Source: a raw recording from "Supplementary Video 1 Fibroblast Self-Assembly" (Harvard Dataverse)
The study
The record concerns engineered tissue made from normal human dermal fibroblasts (NHDFs). The paper's text was not available here, so its wider aims are not described.

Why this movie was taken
It follows NHDFs seeded as a single-cell suspension in an agarose gel around a central round agarose peg. No treatment or stimulus is stated. One fixed low-magnification field is viewed along the peg's axis; the top and bottom of the seeded area extend beyond the frame. The image is greyscale transmitted light (brightfield, inferred from appearance), unevenly lit, with no fluorescent marker stated. There are 86 frames, one every 30 min, from 0.0 to 42.5 h by the authors' timestamps; the delay between seeding and the first frame is unknown, as are cell number and medium. Scale is about 5.5 µm per pixel (field about 5.7 x 4.3 mm). The frames come from a JPEG-compressed video reduced in size, which limits fine detail. Flat grey rectangles at top right and bottom right cover the timestamp and scale bar and are not sample. This is a single recording, without replicates or controls.

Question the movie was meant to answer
How, if at all, does the distribution of the fibroblasts around the peg change over the recording, and when?

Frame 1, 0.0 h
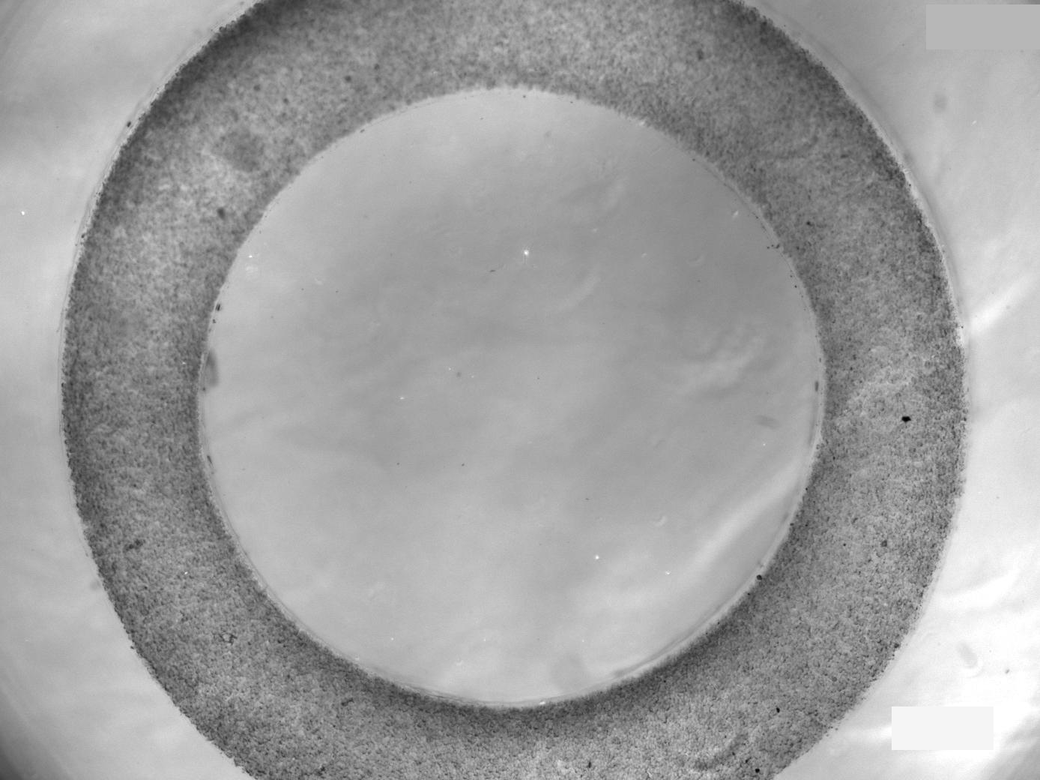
The system is a dense population of normal human dermal fibroblasts confined to a ring-shaped agarose trough around a central peg. Agarose offers these cells almost no adhesive ligand, so their integrins and cadherins can engage mainly neighbouring cells and whatever matrix, such as fibronectin, the cells deposit. In other non-adhesive agarose moulds with a peg, dermal fibroblasts adhere to one another, pull through their cytoskeletons and form a ring with circumferential tension (PMC8981917). Around this peg, that tension should draw the tissue inward until the peg blocks it, leaving a ring under self-generated hoop stress. The recording asks whether these cells do this, and when.

At present the fibroblasts still look like a settled suspension. They fill the trough from its outer wall to the peg, a band about 0.75 mm wide around a peg roughly 3.4 mm across, with a fine-grained texture that suggests many small, separate or loosely touching cells. The outer margin follows the agarose wall with no clear gap, so no contraction is evident yet. Density varies modestly, with darker patches and a few clumps, probably from uneven settling, although uneven lighting contributes. Early cell–cell adhesion may already have begun, since the time since seeding is unknown, but this magnification cannot show it.

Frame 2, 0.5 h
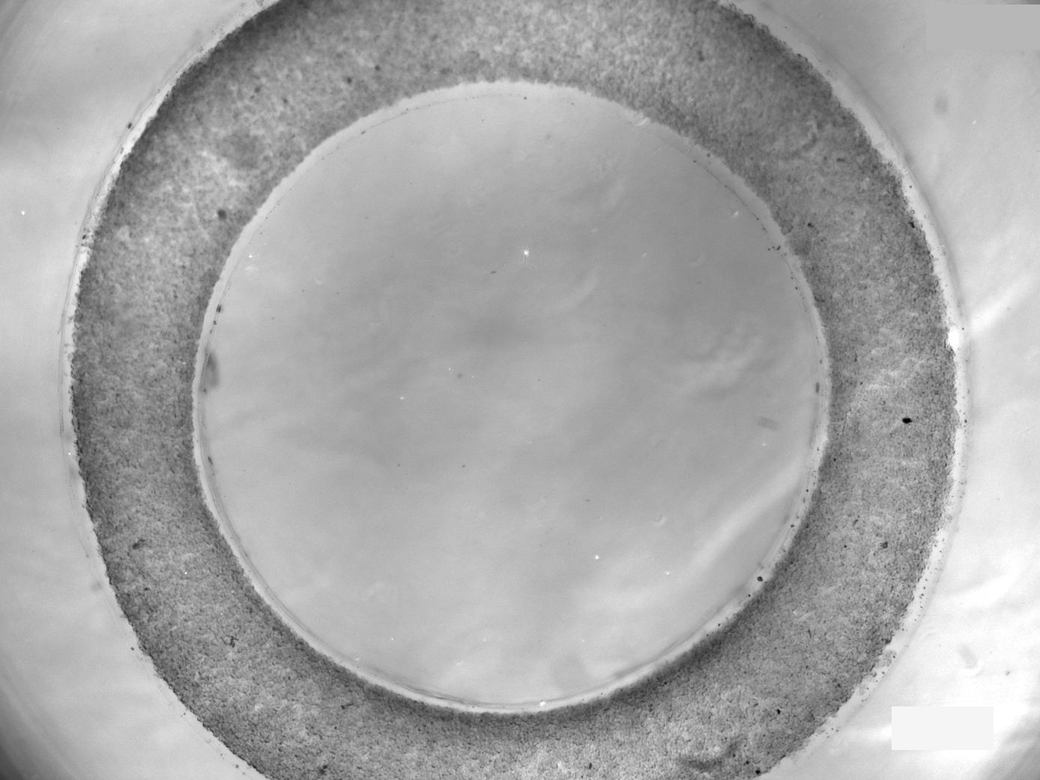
The fibroblasts are already pulling together: within half an hour the population has compacted across its width and drawn away from both agarose surfaces. A cell-free gap of about 50 µm opens along much of the outer wall, and a narrower one of about 30 µm opens around the peg. The band narrows by roughly a tenth. A few cells or small clumps stay behind at the wall, while the rest withdraws as a fairly continuous margin, so the cells are probably already mechanically linked.

The direction matters. Hoop tension alone would press the inner margin against the peg, yet that margin moves outward all the way round, which also rules out a sideways drift. Local, roughly isotropic pulling between neighbours, probably through actomyosin acting on new cell–cell contacts, fits better at this stage. Passive settling toward mid-trough could contribute. My earlier expectation of purely inward movement was too simple.

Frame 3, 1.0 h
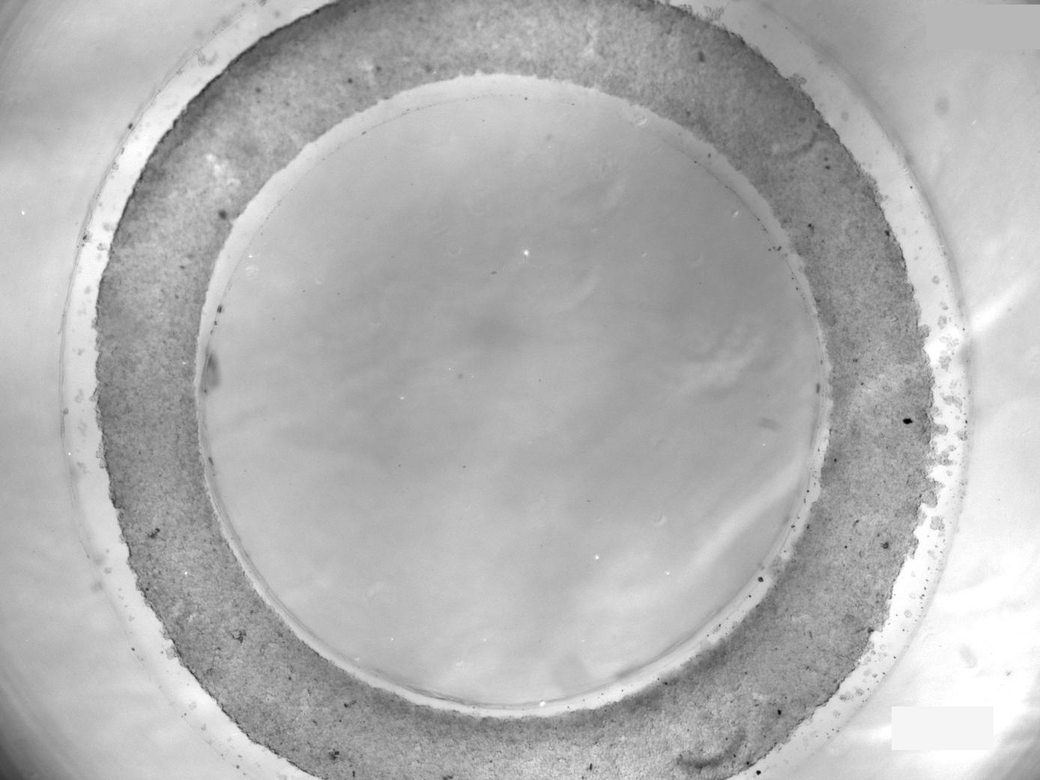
The fibroblasts' compaction speeds up and becomes lopsided. Their outer margin retreats about 130 µm in half an hour, roughly 4 µm/min, widening the outer gap to about 150–200 µm, and the band narrows by nearly a fifth more. That is faster than fibroblasts usually crawl, so cells are probably drawn in by contraction summed across many linked neighbours.

The inner margin is split. It withdraws a further 20–60 µm from the peg along the upper left, top, upper right and lower right, but stays put along the lower left and edges back 20–30 µm on the left. The sheet is therefore still shrinking from both faces around much of the ring, with the outer face moving several times farther. Local, isotropic pulling probably continues, and the excess of inward motion suggests that circumferential tension has joined it.

The cohesive margin is sharper and darkest at the upper left, probably where cells pile up. Small aggregates stay behind in the outer gap, most numerous on the right beside a ragged margin, probably because their contacts with the main sheet were too weak and broke.

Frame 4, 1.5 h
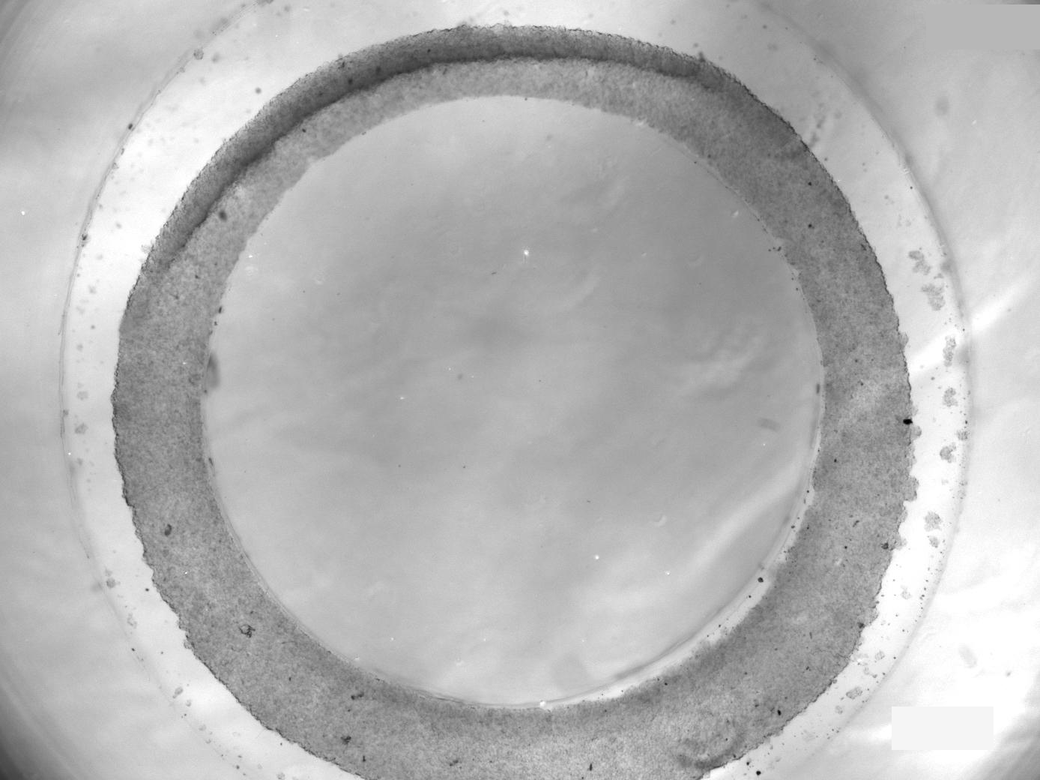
The fibroblast sheet now slides inward onto the peg, and its most mobile side folds. Around the top and upper left, the inner margin closes its gap and comes to rest along the peg edge, while the outer margin retreats about 200–300 µm, against roughly 100 µm on the left and right. Because the whole sheet moves inward here, circumferential tension probably now outweighs local, isotropic pulling, with the peg acting as the stop.

A darker outer strip, about 150–200 µm wide and ending in a sharp crease, suggests that the rim has curled over the sheet, doubling its thickness. Unequal contraction between the upper and lower cell layers, or buckling as the rim is drawn to a smaller circumference, could do this. The dark margin I attributed to piled-up cells at 1.0 h may have been this curl beginning. That the sheet bends without tearing supports strong cell–cell cohesion, although stragglers remain isolated in the outer gap.

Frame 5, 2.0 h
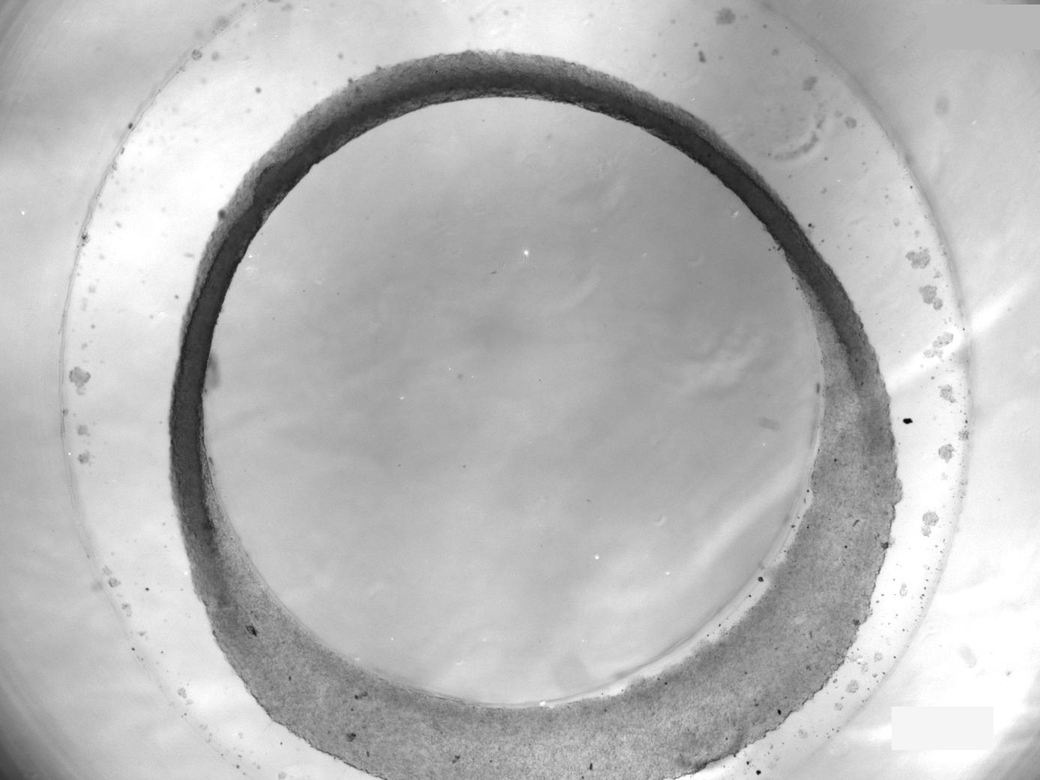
The fibroblast sheet is collapsing into a thick cord against the peg, and the folding spreads in both directions around the ring from where it began. On the left the band shrinks from about 480 to 180 µm in half an hour, roughly 10 µm/min, and becomes uniformly dark. This suggests that cells are being stacked in depth as the tissue narrows, supporting the earlier fold-over idea.

The lower part is still a broad, pale sheet, with its inner gap open on the lower right, and tapers continuously into the cord. Probably each folded stretch tips its neighbour over through cell–cell junctions, although uneven cell density or adhesion to the agarose could also set this order. Along the top, dark tissue now lies nearest the peg with a paler strip outside it, reversing the earlier pattern, as if the folded rim had rolled inward.

The visible ring stays continuous through this collapse, so its contacts bear the load. Stranded cells beyond it on the right are gathering into small clumps of their own.

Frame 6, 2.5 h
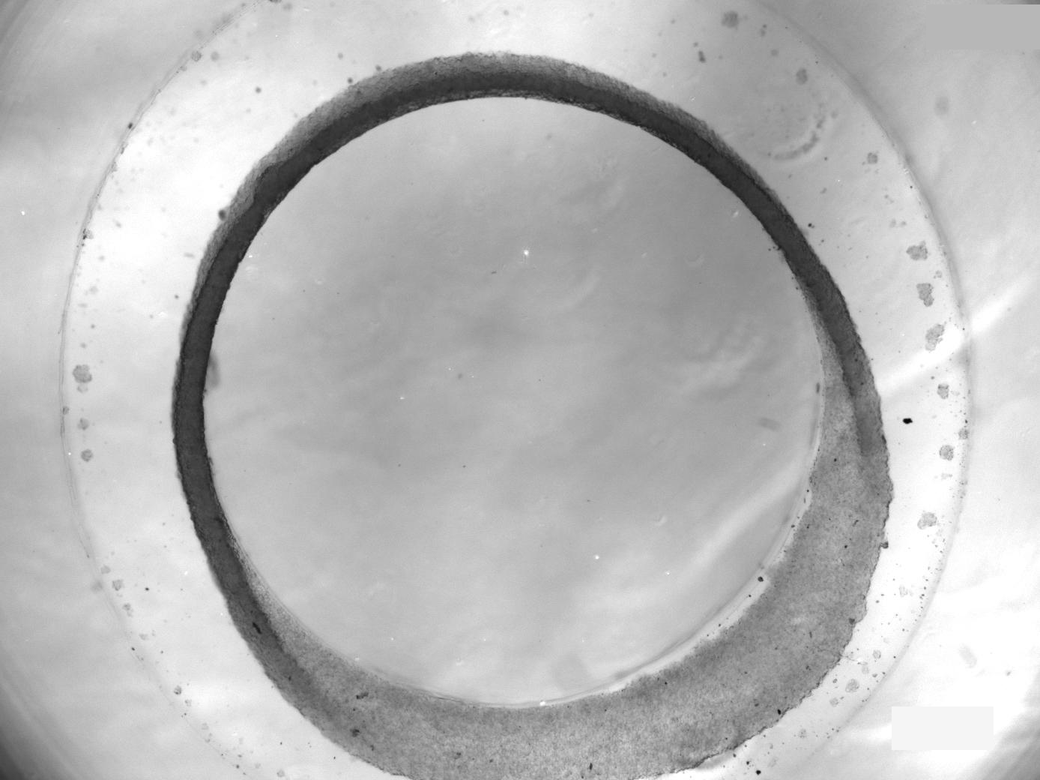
The fibroblasts' fold is now travelling around the ring like a closing zip, while the stretch already rolled into a cord holds nearly steady at about 180 µm on the left. On the lower left, the end of the dark fold advances roughly 0.65 mm in half an hour, against only about 0.1 mm on the right. That continuous advance supports folded tissue tipping its neighbour over. The strongly unequal speeds suggest that local density, cohesion or grip on the agarose also matters.

On the lower left, the rim moves inward roughly 120 µm beside a dark clump that shifts only about 40 µm, and a clump farther ahead stays still. The rim therefore closes over or against a lagging interior, as folding would predict, though crowding within the sheet could contribute.

Stranded aggregates also become rounder and more compact, so the fibroblasts probably contract locally without being connected to the ring.

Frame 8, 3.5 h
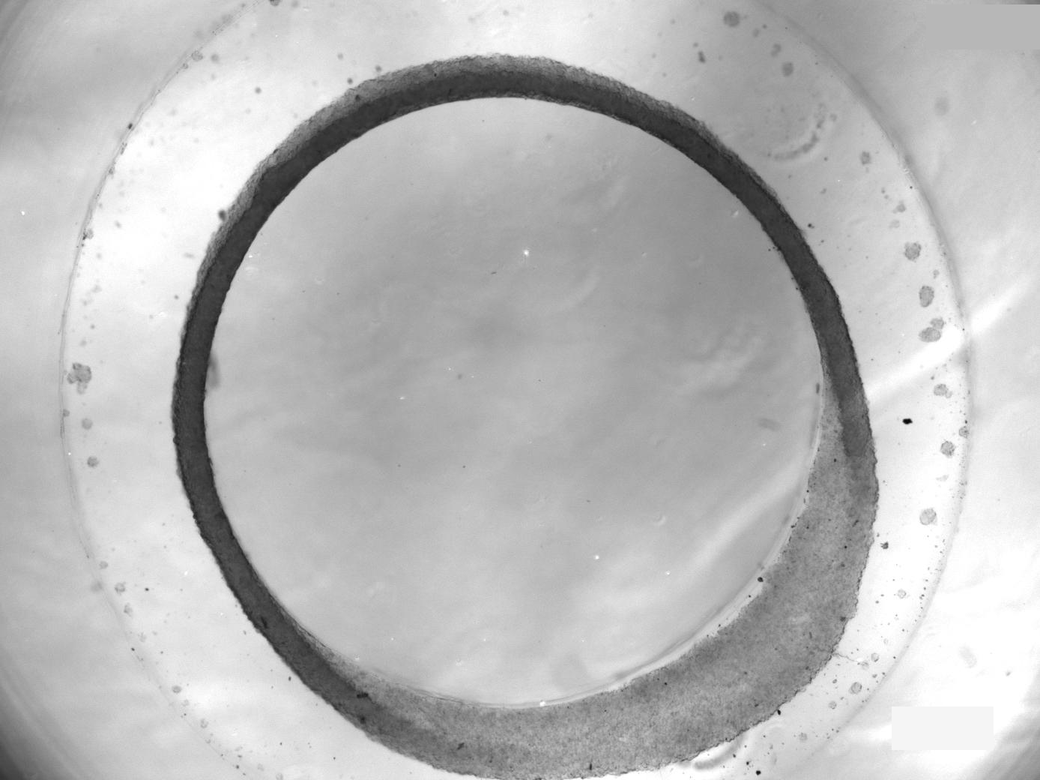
The fibroblast ring keeps closing its fold, but more slowly: the lower-left front advances about 0.6 mm in an hour, roughly half its speed in the preceding half hour, and most of that comes early. The front on the right still creeps, gaining about 0.1–0.3 mm, while its folded rim moves inward and covers more of the pale tissue beside the peg. Resistance may be rising as the tissue thickens, or the remaining sheet may grip the agarose more firmly.

On the lower left, the fold reaches a clump that has stayed almost still in the interior, strengthening the case for a rim closing over lagging tissue. The unfolded sheet also contracts: its outer margin retreats by roughly 50–80 µm on the right and comes into view along the bottom.

The cord on the left stays near 180 µm, probably because cell packing and the peg now balance contraction. Outside the ring, neighbouring aggregates join into lobed clusters, so stranded cells can still cohere.

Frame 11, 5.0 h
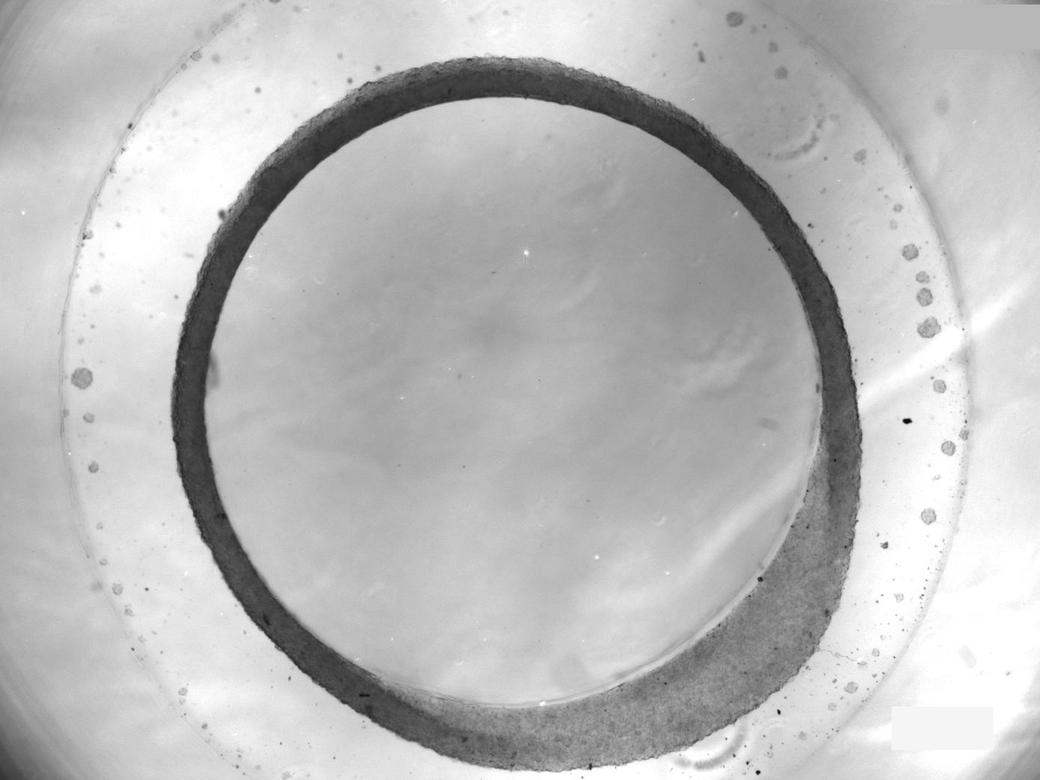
The fibroblast ring is still closing, but the fold now creeps. Each front gains only about 0.3 mm in 1.5 h, and the right-hand front makes most of its advance before 4.5 h, consistent with rising resistance in the remaining sheet. On the right, the outer margin retreats about 50–105 µm and the fold's inner edge moves across the pale tissue beside the peg. A dark spot it passes belongs to the mould, since it has not moved since 0 h, so it says nothing about whether the tissue beneath lags.

The unfolded sheet also slides inward: its gap from the peg nearly closes on the lower right as its outer margin withdraws. Circumferential tension is probably now seating this last part too. The left cord holds near 180 µm.

Stranded lobed clusters on both sides round up toward single compact aggregates within an hour or so. Cell rearrangement driven by adhesion and cortical tension probably minimises their exposed surface, as in other fusing spheroids.

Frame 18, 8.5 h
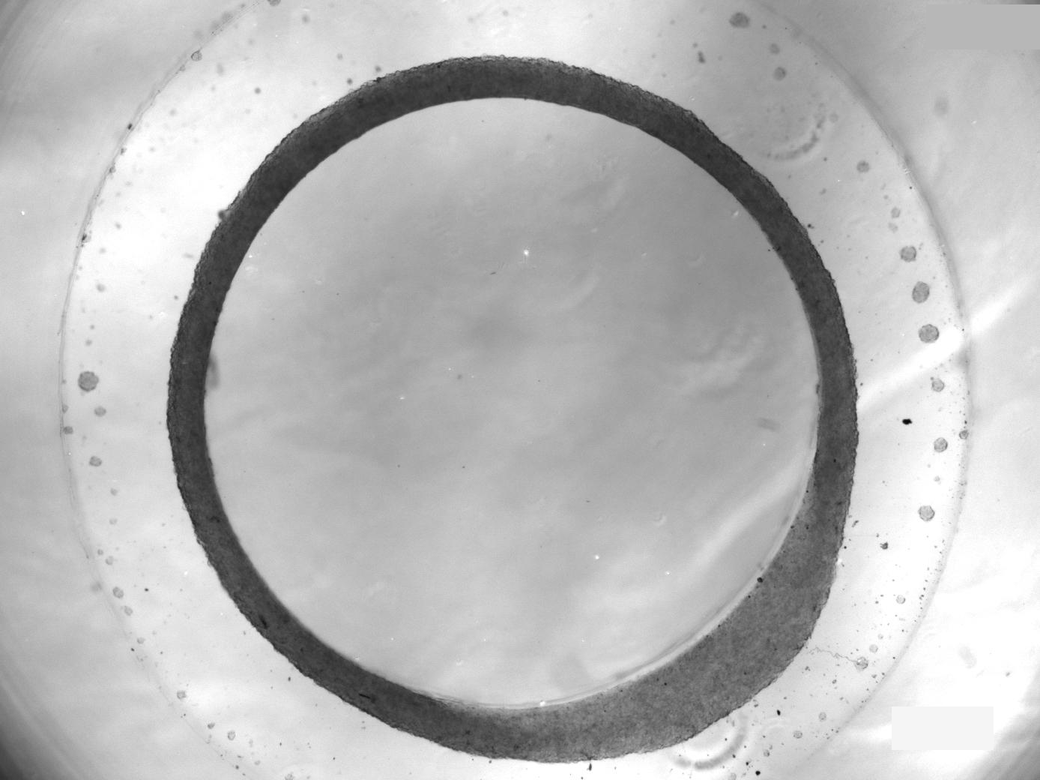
The fibroblast ring is shifting from rapid folding to slow evening-out. The two fold fronts nearly stall and blur. The remaining pale sheet, mainly at the lower right, darkens gradually while its outer margin retreats only about 50 µm in 3.5 h, so its cells are probably packing more densely or stacking deeper.

The finished cord, in contrast, broadens slightly, from about 170 to 200 µm on the left, with a similar trend at the upper right. It is therefore not fixed in a simple force balance, as I had implied. Cells may be moving along the ring from the bulky part under tension, or the roll may be relaxing and flattening locally; cell tracks or height would distinguish these. Along the top, the paler outer strip becomes as dark as the rest, suggesting that the folded layers are merging into one tissue.

Outside the ring, two neighbouring aggregates on the right fuse into one, so stranded fibroblasts remain cohesive and mobile.

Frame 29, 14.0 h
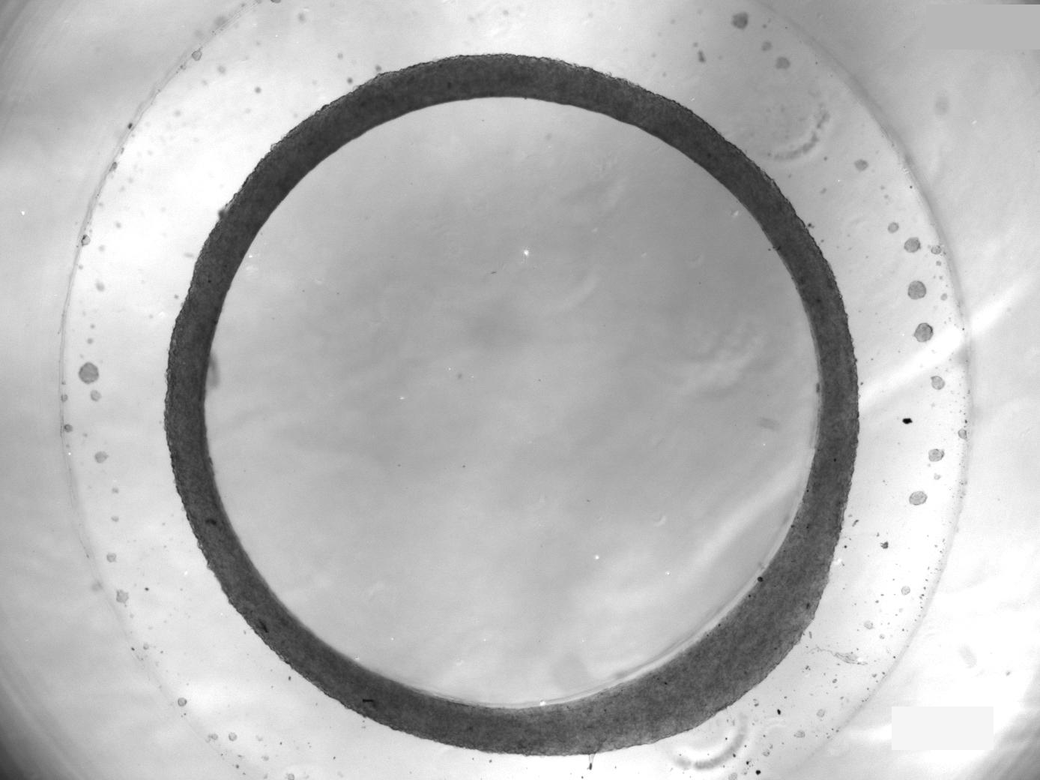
The fibroblast ring has moved from folding to slow redistribution, and its thickest part is consolidating. Over 5.5 h the outer margin at the lower right retreats only about 35–45 µm, near 7 µm/h, while the pale tissue there darkens steadily and its contrast with the cord shrinks, though it stays paler. Its cells are probably still packing or stacking deeper under residual hoop tension, with the peg and tissue crowding resisting further inward movement.

The cord elsewhere broadens only slightly, to about 220 µm on the left. From about 11 h, dark clumps embedded in the lower-left cord begin to slide toward the bulge, by about 20–30 µm, while specks fixed to the mould stay put. Tissue is therefore starting to move along the ring, but toward the bulky part, not out of it as I suggested.

Where the margin withdraws past a speck on the agarose at the bottom of the ring, a thin tapering strand keeps the tissue tied to it from about 11.5 h, so the fibroblasts do grip a few points. Near the lower-right wall, a stranded aggregate flattens along a fixed line in the mould floor, also by about 11.5 h. Two aggregates on the right draw closer, from about 380 to 255 µm between centres, moving in opposite directions, so drift of the medium is unlikely; crawling or a matrix tether could explain it.

